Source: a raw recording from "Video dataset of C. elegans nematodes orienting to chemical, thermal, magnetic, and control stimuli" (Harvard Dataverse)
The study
The authors film groups of wild-type C. elegans on agar in chemical, thermal, magnetic or control conditions, one movie per assay, and track the animals' centroids to compare migration strategies.

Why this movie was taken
It is one of many repeats, here a control for the magnetic assay. The coils carry the current used for a 0.65 gauss field, but antiparallel, so there is no net field, only any heat or electrical disturbance. Nominally 20-30 day-1 adult N2 worms are placed in a droplet at the centre of a 10 cm square of agar and can crawl away only once it is absorbed (time not recorded). Single greyscale USB-microscope view, no fluorescent marker; worms are small bright curves that merge when clumped and may leave or re-enter the view. Only the central ~36 mm is seen, roughly 56 µm/pixel (inferred). 360 frames, 5 s apart, about 30 min (inferred; no clock). Undulations are not resolved. Background subtraction and dimming also dim worms that stay put and leave dark halos around clumps. Fixed marks are taken to be plate features, reflections or pen marks. Image orientation is arbitrary.

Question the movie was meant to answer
How do worms move and distribute over time from the release point when the coils are powered without a net magnetic field?

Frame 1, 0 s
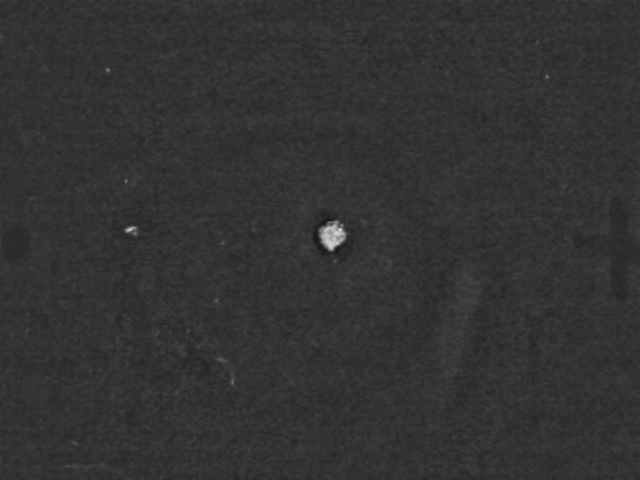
The system is a group of day-1 adult C. elegans, each about 1 mm long, still packed together at the release point. An adult crawls by sending alternating dorsal and ventral muscle contractions along its body, driven by motor neurons, and it steers by mixing forward runs with reversals, sharp turns and gradual curving. Sensory neurons bias those choices; in other work the AFD pair senses temperature and has been implicated in magnetic orientation (PMC4525075), although a blinded replication found no magnetic sense (PMC5898909). Here the antiparallel coils cancel the field, so the movie tests whether coil heat or electrical disturbance alone biases the worms' spread. With no usable cue, they should disperse without a shared heading, although individual paths may still be fairly straight, as found on plates without stimuli (PMC3818405).

At this moment the worms form one compact, mottled mass roughly 1.6 mm across, barely longer than a single adult, so bodies must overlap or coil and cannot be counted. Surface tension of the remaining droplet probably confines them, since worms in a liquid film can thrash but gain little traction to leave; mutual clumping could contribute. No clear worm-shaped body lies on the agar just outside the mass, so dispersal has apparently not begun. The small bright object well away from the mass could be a plate mark or a stray worm; only movement would tell.

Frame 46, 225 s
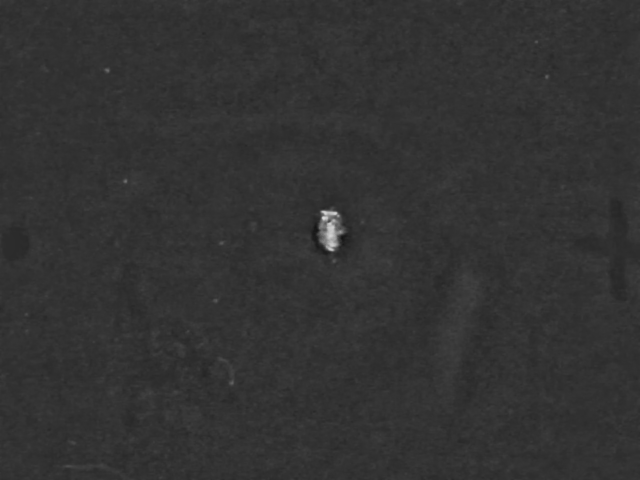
The clustered worms are alive and pushing against one another and the liquid, but they still cannot break away. The round mass grew ragged, with short protrusions pointing different ways from one moment to the next, and is now about 2.4 mm long and 1.5 mm wide. A straight bar about one adult long at one end is probably a body pressed against the boundary, though glare from the liquid's edge could look similar. Thrashing probably deforms the droplet while surface tension pulls bodies back; absorption may also be thinning it. No worm is seen crossing from the mass onto open agar, so the stretching is not yet evidence of a heading.

The distant object noted at 0 s was a worm, so at least one animal was already free. It crawled at about 0.2 mm/s with frequent changes of direction, so its net progress was slower, and it left the view near 95 s. A worm, perhaps the same one, reappeared along that margin from about 125 to 155 s and again from about 165 to 190 s, and none is free in view now. Such reorienting crawling without long straight runs is normal off food. One track cannot reveal a coil effect.

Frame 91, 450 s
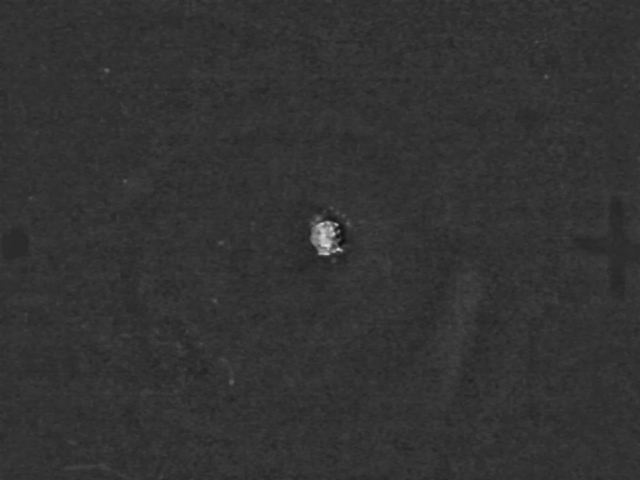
The clustered worms are still active and still held together: over nearly four minutes the mass keeps reshaping without releasing anyone onto open agar. The long axis seen at 225 s did not persist. The group became wedge-shaped, tilted, lengthened again, and is now rounded and about 1.9 mm across, with its centre staying within a fraction of a millimetre of the release point. This reversibility fits bodies bending against a liquid boundary that keeps pulling them back, and argues that the earlier stretching was not the start of a shared heading. In other work, swimming adults beat at about 2 Hz, too fast to resolve here.

The bar-like feature has appeared at opposite ends of the mass, so it is not a fixed plate reflection, though a body and glare from a moving liquid edge both remain possible. Faint specks now rim one side, perhaps debris or eggs stranded by the droplet margin. Confinement still hides any coil effect.

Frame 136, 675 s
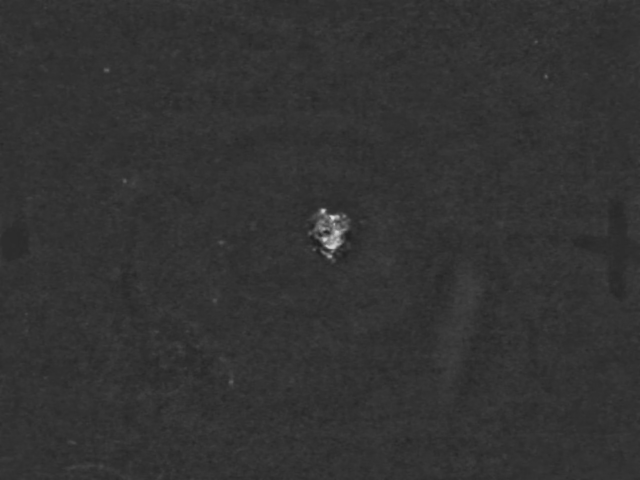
The clustered worms are loosening but have not dispersed. The compact body mass of 450 s has become an open, uneven tangle with gaps between brighter strands, and it is now about 2.3 mm wide and 3 mm long if the marginal strand is included. The droplet is probably thinning as the agar absorbs it, so bodies that overlapped in depth settle side by side; background subtraction could exaggerate the gaps. The strand, about one adult long, may be a worm trying to leave, but it still lies against the group.

The protruding side changed repeatedly, and the centre stayed near the release point, so the worms show no shared heading. Specks first rimmed one side, then the opposite side as the bodies shifted, which fits debris or eggs around the liquid margin being alternately covered and exposed. No worm is visible on the agar away from the group after more than 11 minutes, so the release delay still dominates over any coil effect.

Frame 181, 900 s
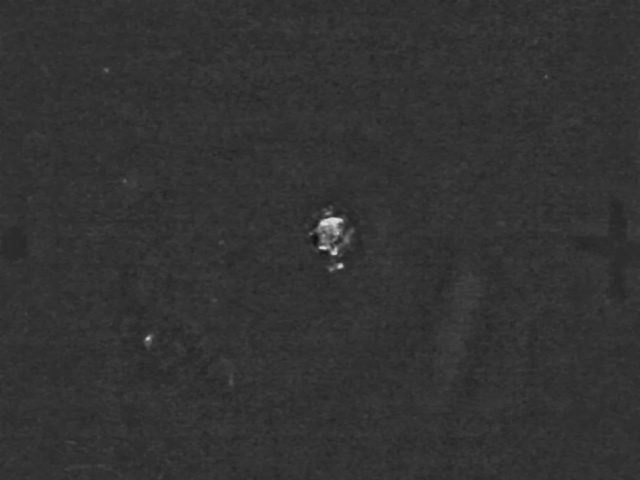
One worm has now made a complete excursion: it left the mass, crawled a wide loop over open agar and came back, so the droplet no longer holds every animal. It slipped from the margin at about 795–800 s, ran at roughly 0.28 mm/s to nearly 11 mm from the release point by 850 s, curved round and was back beside the mass by 895 s. The animal now lying just beyond the mass, across a narrow gap, is most likely this returner skirting the margin, so its position marks an arrival, not an exit. An earlier departure was much shorter: a body protruded from about 700 s, lay clear of the mass by less than 1 mm at 720–730 s, and had merged with it again by 735 s.

Liquid may have pulled that first body back, but it cannot explain the second return, in which the worm turned around far beyond any film and crawled in. Chance curving or a cue from the other worms could; one trip cannot decide. The remaining bodies packed together again, making the loosening at 675 s partly reversible rather than steady drainage alone.

Another animal came in at the margin of the view near 730 s and wandered inward at about 0.13 mm/s along its path, mixing runs with turns and near-stops. The differing paths show no shared heading, and are too few to exclude a coil effect.

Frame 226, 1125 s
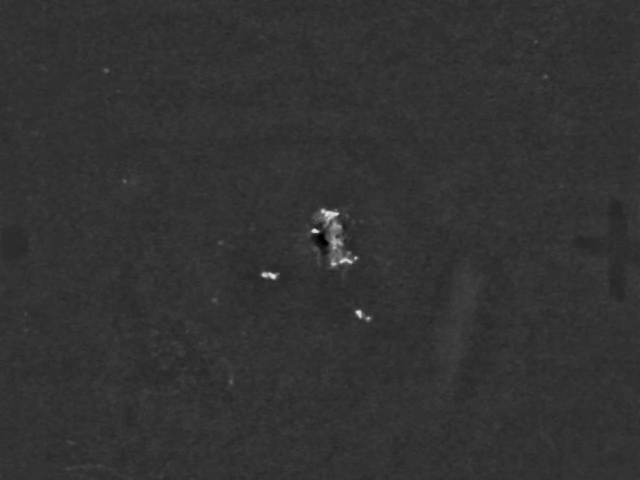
The group still holds most of its worms, but it is loosening and releasing single animals, most of which curve straight back. The animal just outside it at 900 s moved along one flank, up to about 3 mm from the centre, and had rejoined by 930 s. Another left a different flank at about 985 s, swept partway round the group at 0.19 mm/s without going beyond 4 mm from its centre, and merged again by 1035 s. A third crawled out at about 1070–1080 s and has stayed out, now some 5 mm from the centre. The group is a narrow, broken strip about 3 mm long, with curved single bodies along its edges. A dark gap marks ground that bodies or liquid have probably vacated, though background subtraction exaggerates it. Droplet absorption probably weakens the surface tension holding the worms, giving undulating bodies traction.

The visitor that entered before 900 s is still roaming. Between 1050 and 1090 s it shuttled to and fro, covering about 7 mm of path but ending almost where it began; it then ran about 4.6 mm net in 35 s toward the group. The recent leaver, by contrast, has barely advanced since 1090 s. With two free worms on different headings, and two others having circled back, no shared heading is evident.

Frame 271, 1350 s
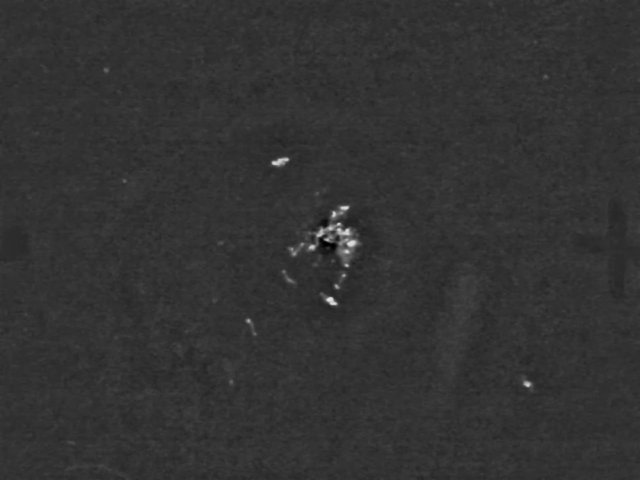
The worms are leaving more often, but some departures are wide loops that bring them back, so a count of free bodies overstates net escape. Only two animals were clearly free at 1125 s; now about seven separate bodies lie on open agar, up to nearly 14 mm from the release point. Their histories differ. The farthest entered from the edge of view near 1280 s. Another left the group at about 1205 s and has wandered ever since, and one set out near 1330 s and is running away. One near the margin is a returner: it left at about 1215 s, swept well over halfway round the group at 0.23 mm/s, as far as 7.5 mm out, and reached the opposite flank by 1335 s. Meanwhile an earlier leaver came back by about 1210 s and two others ran out of view.

These worms turned back on open agar, so liquid did not pull them in; they crawled. Weakening droplet confinement probably still governs how easily worms get out. Release was not smooth: the strip seen at 1125 s had closed into a rounded mass by 1160 s, and the group then broke into distinct bright bodies, probably a shallower layer.

Worms spilled out on several flanks in turn. Most bodies close to the group now share one half of the surroundings, but this includes a returner, and the free worms lie in several directions, so no shared heading is established.

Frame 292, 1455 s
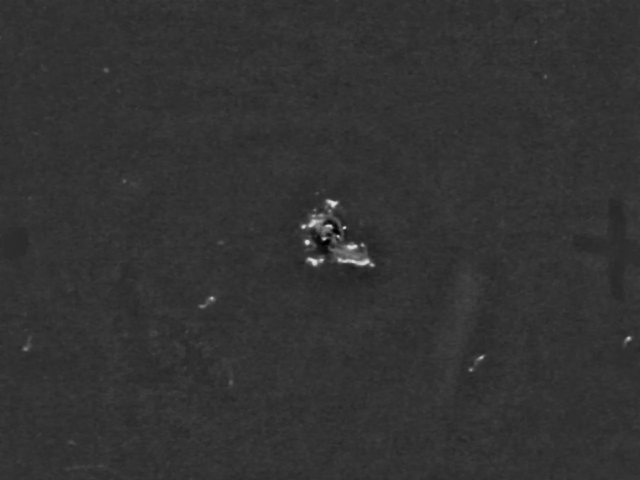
The worms are escaping in ones and twos while others come back, so the number free hardly rises. Most bodies close to the group at 1350 s were gone 20 s later with few worms added farther out, having merged with it again. The worm that set out near 1330 s reached about 7 mm, curved round and crawled back in by 1405 s at 0.2 mm/s, too far out for the droplet to have drawn it. New animals emerged from 1385 s, yet free counts stayed at about three to six, with some leaving the view.

Once clear, worms crawl well. One that left at about 1385 s travelled outward at roughly 0.25–0.28 mm/s to about 18 mm from release. Another, which left at about 1390 s, kept closer to 0.2 mm/s while curving through about a right angle, and is no longer gaining distance. A third left near 1430 s and is running outward. Such sustained runs suggest that traction, rather than locomotor ability, was limiting.

The group has spread to about 4 mm, with separate bodies around its rim. Its straight, 2 mm edge exceeds one adult, so it is probably worms end to end or a liquid margin being pushed outward. All four free worms lie in one half of the surroundings, but on widely divergent bearings; that is too few to show a coil bias.

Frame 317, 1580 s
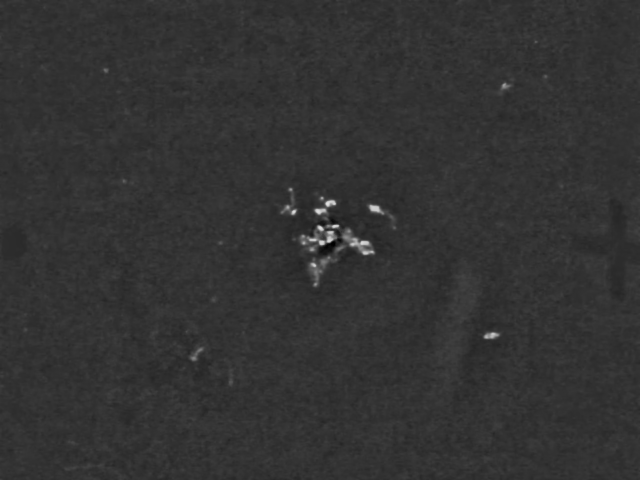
The worms are both escaping and coming back, so the group thins slowly even though free animals crawl fast. The worm that left at about 1390 s and curved round near 11 mm ran inward at about 0.2 mm/s, came within about 4 mm of release by 1510 s, and then merged with the group: a round trip of some two minutes and 24 mm. It crawled back, so its return needs no liquid; chance turning, its own curvature or attraction to other worms could explain it. Residual moisture is an unlikely lure, since N2 adults on agar move away from wetter areas in other work (PMC4759535).

The group's straight 1455 s edge vanished within 20 s, and the worms gathered into about 3 mm by 1520 s. Bodies then spilled out on several flanks. One left near 1500 s, swept about halfway round the group at roughly 0.3 mm/s, and then struck outward on the opposite side to more than 10 mm. Outlying bodies now span about 6 mm around a dense core, so the droplet's hold is probably weakening further.

Elsewhere, one worm left the view, another curved through a broad U-turn before nearly stopping, and a third entered from the opposite side, came inward and paused. Runs, turns and pauses on such unlike headings give no sign of a coil-driven bias.

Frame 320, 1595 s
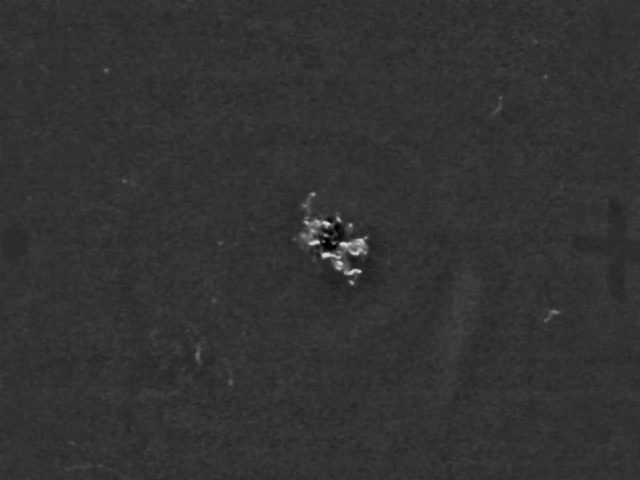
The worms are lingering around the release point rather than streaming away, and several now look as if they are crawling, not trapped. Outlying bodies drew in, so most of the group lies within about 4 mm, although stragglers still stretch it to more than 5 mm. One apparent returner skirted the group at about 0.3 mm/s, though its identity is not secure. The dense core has opened into a dark centre holding fainter bodies, though background subtraction deepens it. One bright body at the rim bends in an S, the wave typical of crawling on agar, suggesting thinner liquid there.

Local search after losing food could make worms turn often and stay, but in other work the extra turning decays with a time constant of about nine minutes (PMC12310198), so it should be fading after more than 26 minutes here. Contacts among the crowded worms, or some attraction between them, may help to hold them.

Among free worms, one ran outward about 3.6 mm at 0.24 mm/s, another advanced about 1 mm then doubled back, by reversal or sharp turn, and a third bent without travelling. These three behaviours share no heading.

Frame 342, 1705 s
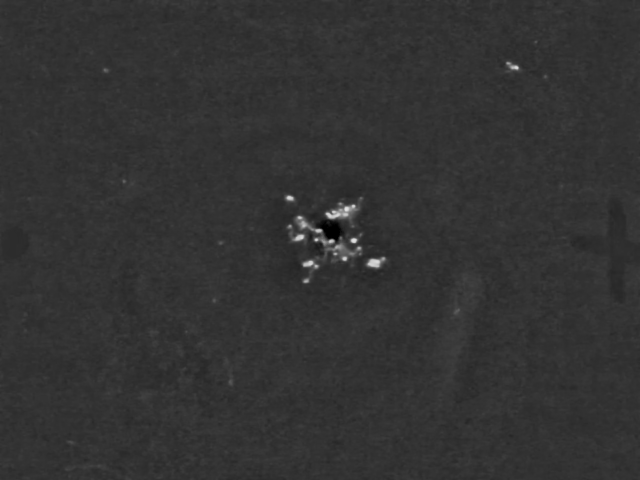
The worms have momentarily cleared the release spot while many still linger around it. The dark centre, about 1.4 mm wide and close to the original mass in size, held bodies crossing it up to a few seconds ago and now shows none; subtraction deepens it, but separate bodies and small clumps clearly surround it on all flanks, spread over about 5.5 mm. The droplet is probably largely absorbed, leaving animals free to crawl across or away.

Other worms ran away steadily. Four apparent single tracks reached the edge of view, two of them on the same side and the others on different bearings, at roughly 0.15–0.3 mm/s. One covered about 15 mm in 85 s, nearly straight; another turned sharply early on before its long outward run. The traffic also went the other way: the worm that had entered from the view's edge and paused ran inward at about 0.3 mm/s and met the group near 1630 s. About six worms were free at 1670 s but only two or so are now, mainly through departures. Diverging sustained runs and one inward run fit movement without a shared cue, though few tracks cannot exclude a weak bias.

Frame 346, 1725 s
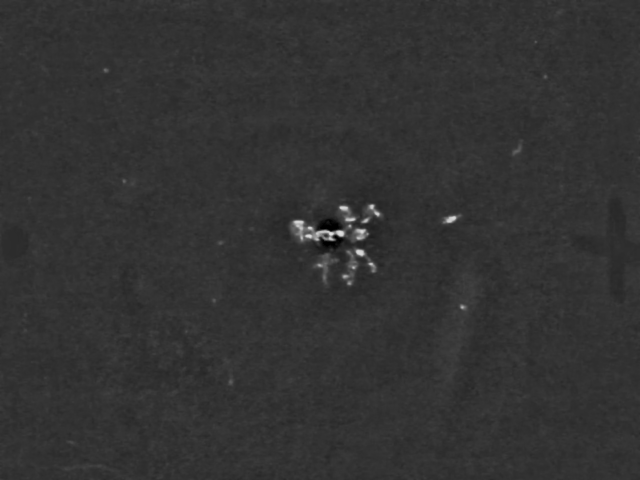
The worms are still re-exploring the release area while a few break away. Bright, curved bodies now lie across the dark centre that was clear at 1705 s, after a fainter one crossed it at 1710 s, so worms pass through the old release spot rather than avoiding it. The group keeps rearranging into small clumps and pairs, yet still spans about 5 mm, which fits frequent turning with repeated contacts better than steady dispersal.

One leaver, probably a single animal, ran outward at about 0.24 mm/s to nearly 7 mm from release. Another body briefly separated behind it at 1720 s, then was gone, probably back in the group. Farther out, one worm curved gradually through about 60° or more without slowing for long, whereas another approached, slowed, then headed back out by reversal or sharp turn. All three free worms lie in the same half of the surroundings, but their headings differ, giving no clear sign of a coil-driven bias.

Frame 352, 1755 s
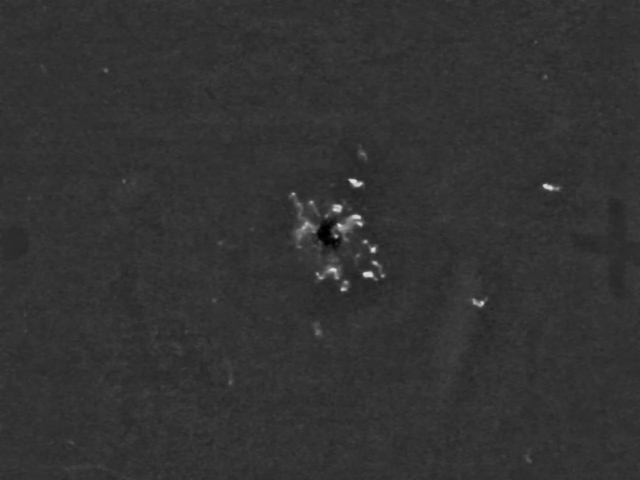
The worms are beginning to shed leavers in opposite directions, while most still mill around the release point. One body separated from one flank and another from roughly the opposite flank, and both kept moving outward at about 0.2 mm/s, to some 5 mm from the centre. A third emerged near the first at 1750 s but has only slid along the margin about 3 mm out, so it has not clearly left. Bright bodies crossed the centre again at 1745–1750 s and had mostly moved off by now, so animals pass through it freely, as expected if the droplet is largely gone.

Farther out, one worm curved gradually through about 45° at roughly 0.3 mm/s, a sustained run near the top of the pace seen here. Two others came within about 2 mm of each other near 1735 s; afterwards one track led outward and the other alongside, then inward, but their identities may have swapped. If each kept its pace, the fast recent leaver is the one turning back. About six worms are now free, with the newest departures opposing each other, which weakens the one-sided pattern at 1725 s and any case for a coil-driven bias.

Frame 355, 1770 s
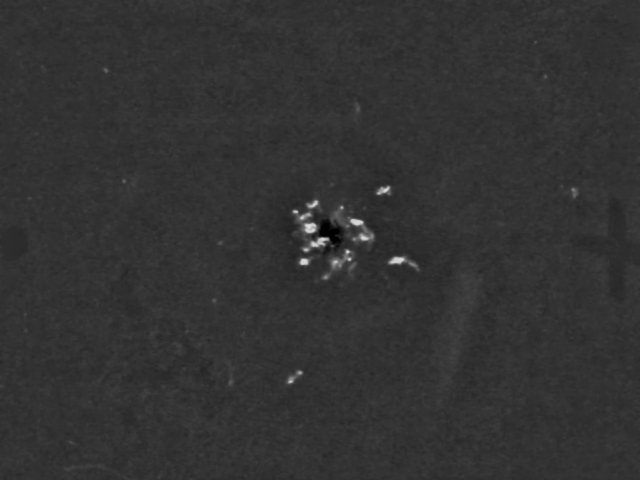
The worms are still dividing between dispersal and local search, and the leavers have now made real progress in opposite directions. One pulled steadily away at about 0.17 mm/s to some 7 mm from release, while another on the opposite side curved as it ran at about 0.2 mm/s, to roughly 8 mm. This supports my 1755 s view that these worms had broken free. The third has mostly crawled around the group's margin, only 4 mm from the centre, so its departure is less certain.

Others turn back. One worm ran inward at about 0.3 mm/s; a body nearly 2 mm long now lies on its path, probably that worm meeting one that had strayed from the group. A distant worm went outward, then backed up or turned sharply. Another left the view.

The remaining animals still cross the old centre within a span of nearly 5 mm, as local search would predict. Outward, inward and sideways headings together show no coil-driven bias.

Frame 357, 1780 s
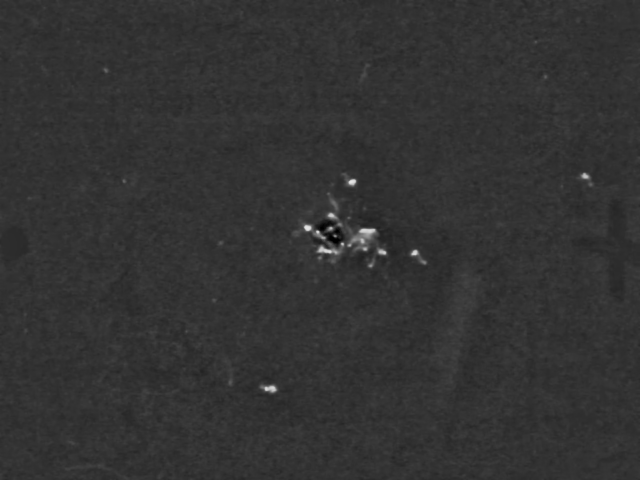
The worms are still split between sustained dispersal and local search, and the two opposing leavers from 1770 s are now well clear of the group. One kept crawling outward at about 0.2 mm/s and the other at about 0.15 mm/s, curving as it went; both are now some 9 mm from release. The third, if it is the same animal, circled the group's margin and came in to just over 3 mm.

The nearly 2 mm body probably was two worms meeting: a single animal now lies there, while the other appears to have joined the group. A distant worm advanced, then nearly stopped.

The lingering worms drew together on several flanks, forming two loose clusters and re-entering the old centre. These shifts of about 1 mm in 10 s are within crawling range, fitting frequent turns with contacts, though residual liquid could help. Headings remain mixed, with no sign of a coil-driven bias.

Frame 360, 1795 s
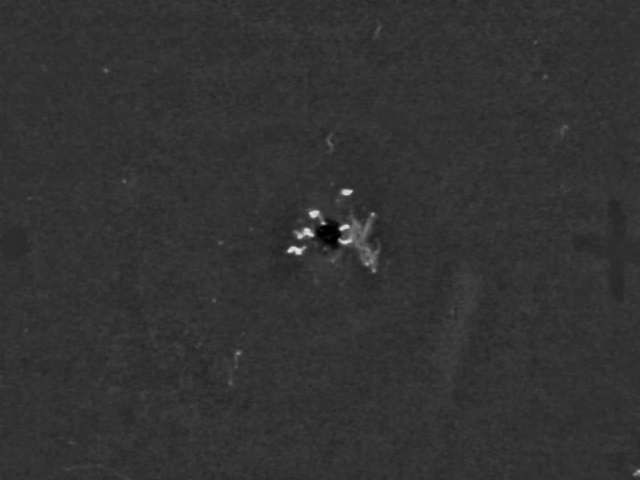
The group is fraying into separate crawlers, though most worms still linger within about 3 mm of the release point. The old centre, occupied at 1780 s, is empty again. Several individual bodies now ring it, some bent into crawling waves, and bodies on two flanks shifted outward about 1 mm in 5 s. A fainter tangle beside them holds worms that have come together with their bodies roughly parallel; they look faint because worms lying along that axis catch less light in this movie, not because they are still. The tangle has kept changing shape from frame to frame, so its worms are active too.

Farther out, one 1780 s leaver kept going, at about 0.15 mm/s, to nearly 12 mm. The other swung through about a right angle at 0.2 mm/s and is now slightly nearer. The margin-circling worm, if the same, now runs outward to 5 mm. Another covered 2.6 mm in 10 s before fading against a plate mark; a distant one resumed crawling mainly sideways, and one appears at the view's edge.

As the movie ends, release and lingering near the centre still shape the distribution, and mixed headings show no evident coil-driven bias, though a weak one cannot be excluded.

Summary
Day-1 adult worms crawl by sending dorsoventral bends along the body, and they disperse by mixing forward runs with reversals, sharp turns and curves. Here their release came first. From 0 to about 700 s the clustered worms stayed in one mass at the release point, which repeatedly changed shape, probably because surface tension pulled thrashing bodies back; one other animal was already free at 0 s. A body first lay clear of the mass at 720–730 s and was back within 5 s. From 795 s single worms crawled out properly, and many came back: the first ran a loop reaching nearly 11 mm and returned by 895 s. Of about a dozen departures that can be followed up to 1500 s, roughly half curved back to the group and half went out of view. The number free therefore rose slowly, and a group of bodies near the margin at 1350 s had mostly merged again within 20 s. By 1580 s the mass had broken into individual bodies spanning about 6 mm. Free worms typically crawled at 0.15–0.3 mm/s. From about 1595 s, many worms lingered within 3 mm, crossing and vacating the old centre, probably with little liquid left to restrain them. At 1795 s several crawlers ringed an empty centre beside a tangle of roughly parallel bodies, with a few farther out.

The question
This movie answers the question partly. With the coils powered but no net field, nearly all worms stayed at the release point for the first 13 minutes; they then left mostly in ones and twos, often looping back. Many were still nearby at 1795 s. Free worms at 1580 s lay in several directions, tracks reached the edge of view on several bearings by 1705 s, and opposing leavers separated at 1755–1780 s, one of which later turned. A one-sided distribution at 1725 s did not persist. No shared heading was evident, but few worms were free, their identities can blur, and some left the view, so a weak bias cannot be excluded. Another sham-current run and a field-cancelled run from the same dataset also kept most worms at the release point for much of the movie, so the slow release is not peculiar to this plate. Without unpowered assays, an effect of coil heat or electrical disturbance cannot be isolated.

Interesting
First, worms kept lingering around the release point after they seemed able to crawl (1595–1795 s). Local search after food loss could contribute, but in other work the extra turning decays with a time constant of about nine minutes (PMC12310198), so it should be fading. Residual moisture is an unlikely lure, because N2 worms on agar prefer drier areas (PMC4759535). Contacts or mutual attraction remain, although N2 worms usually aggregate little. I am fairly sure of the lingering, not its cause. Single-worm releases and varied time off food would separate these.

Second, worms came back from far outside any liquid, for example from 11 mm at 850–895 s and 1455–1510 s and after a sweep well over halfway round the group at 1215–1335 s. Steady curvature of the path could return a worm by chance; a cue from the group, such as secreted attractants, would do it more reliably. I am confident the returns were crawled, and unsure whether they were directed. Comparing return rates with randomly turned versions of the same tracks, or removing the group once a worm has left, would test this.

Third, exits were uneven, with several worms leaving at 1385–1390 s after a run of merges. Local failure of the liquid margin, collisions or shared arousal could synchronise them, or chance might. My confidence is low. Faster, magnified filming with a visible droplet edge and marked worms would decide.

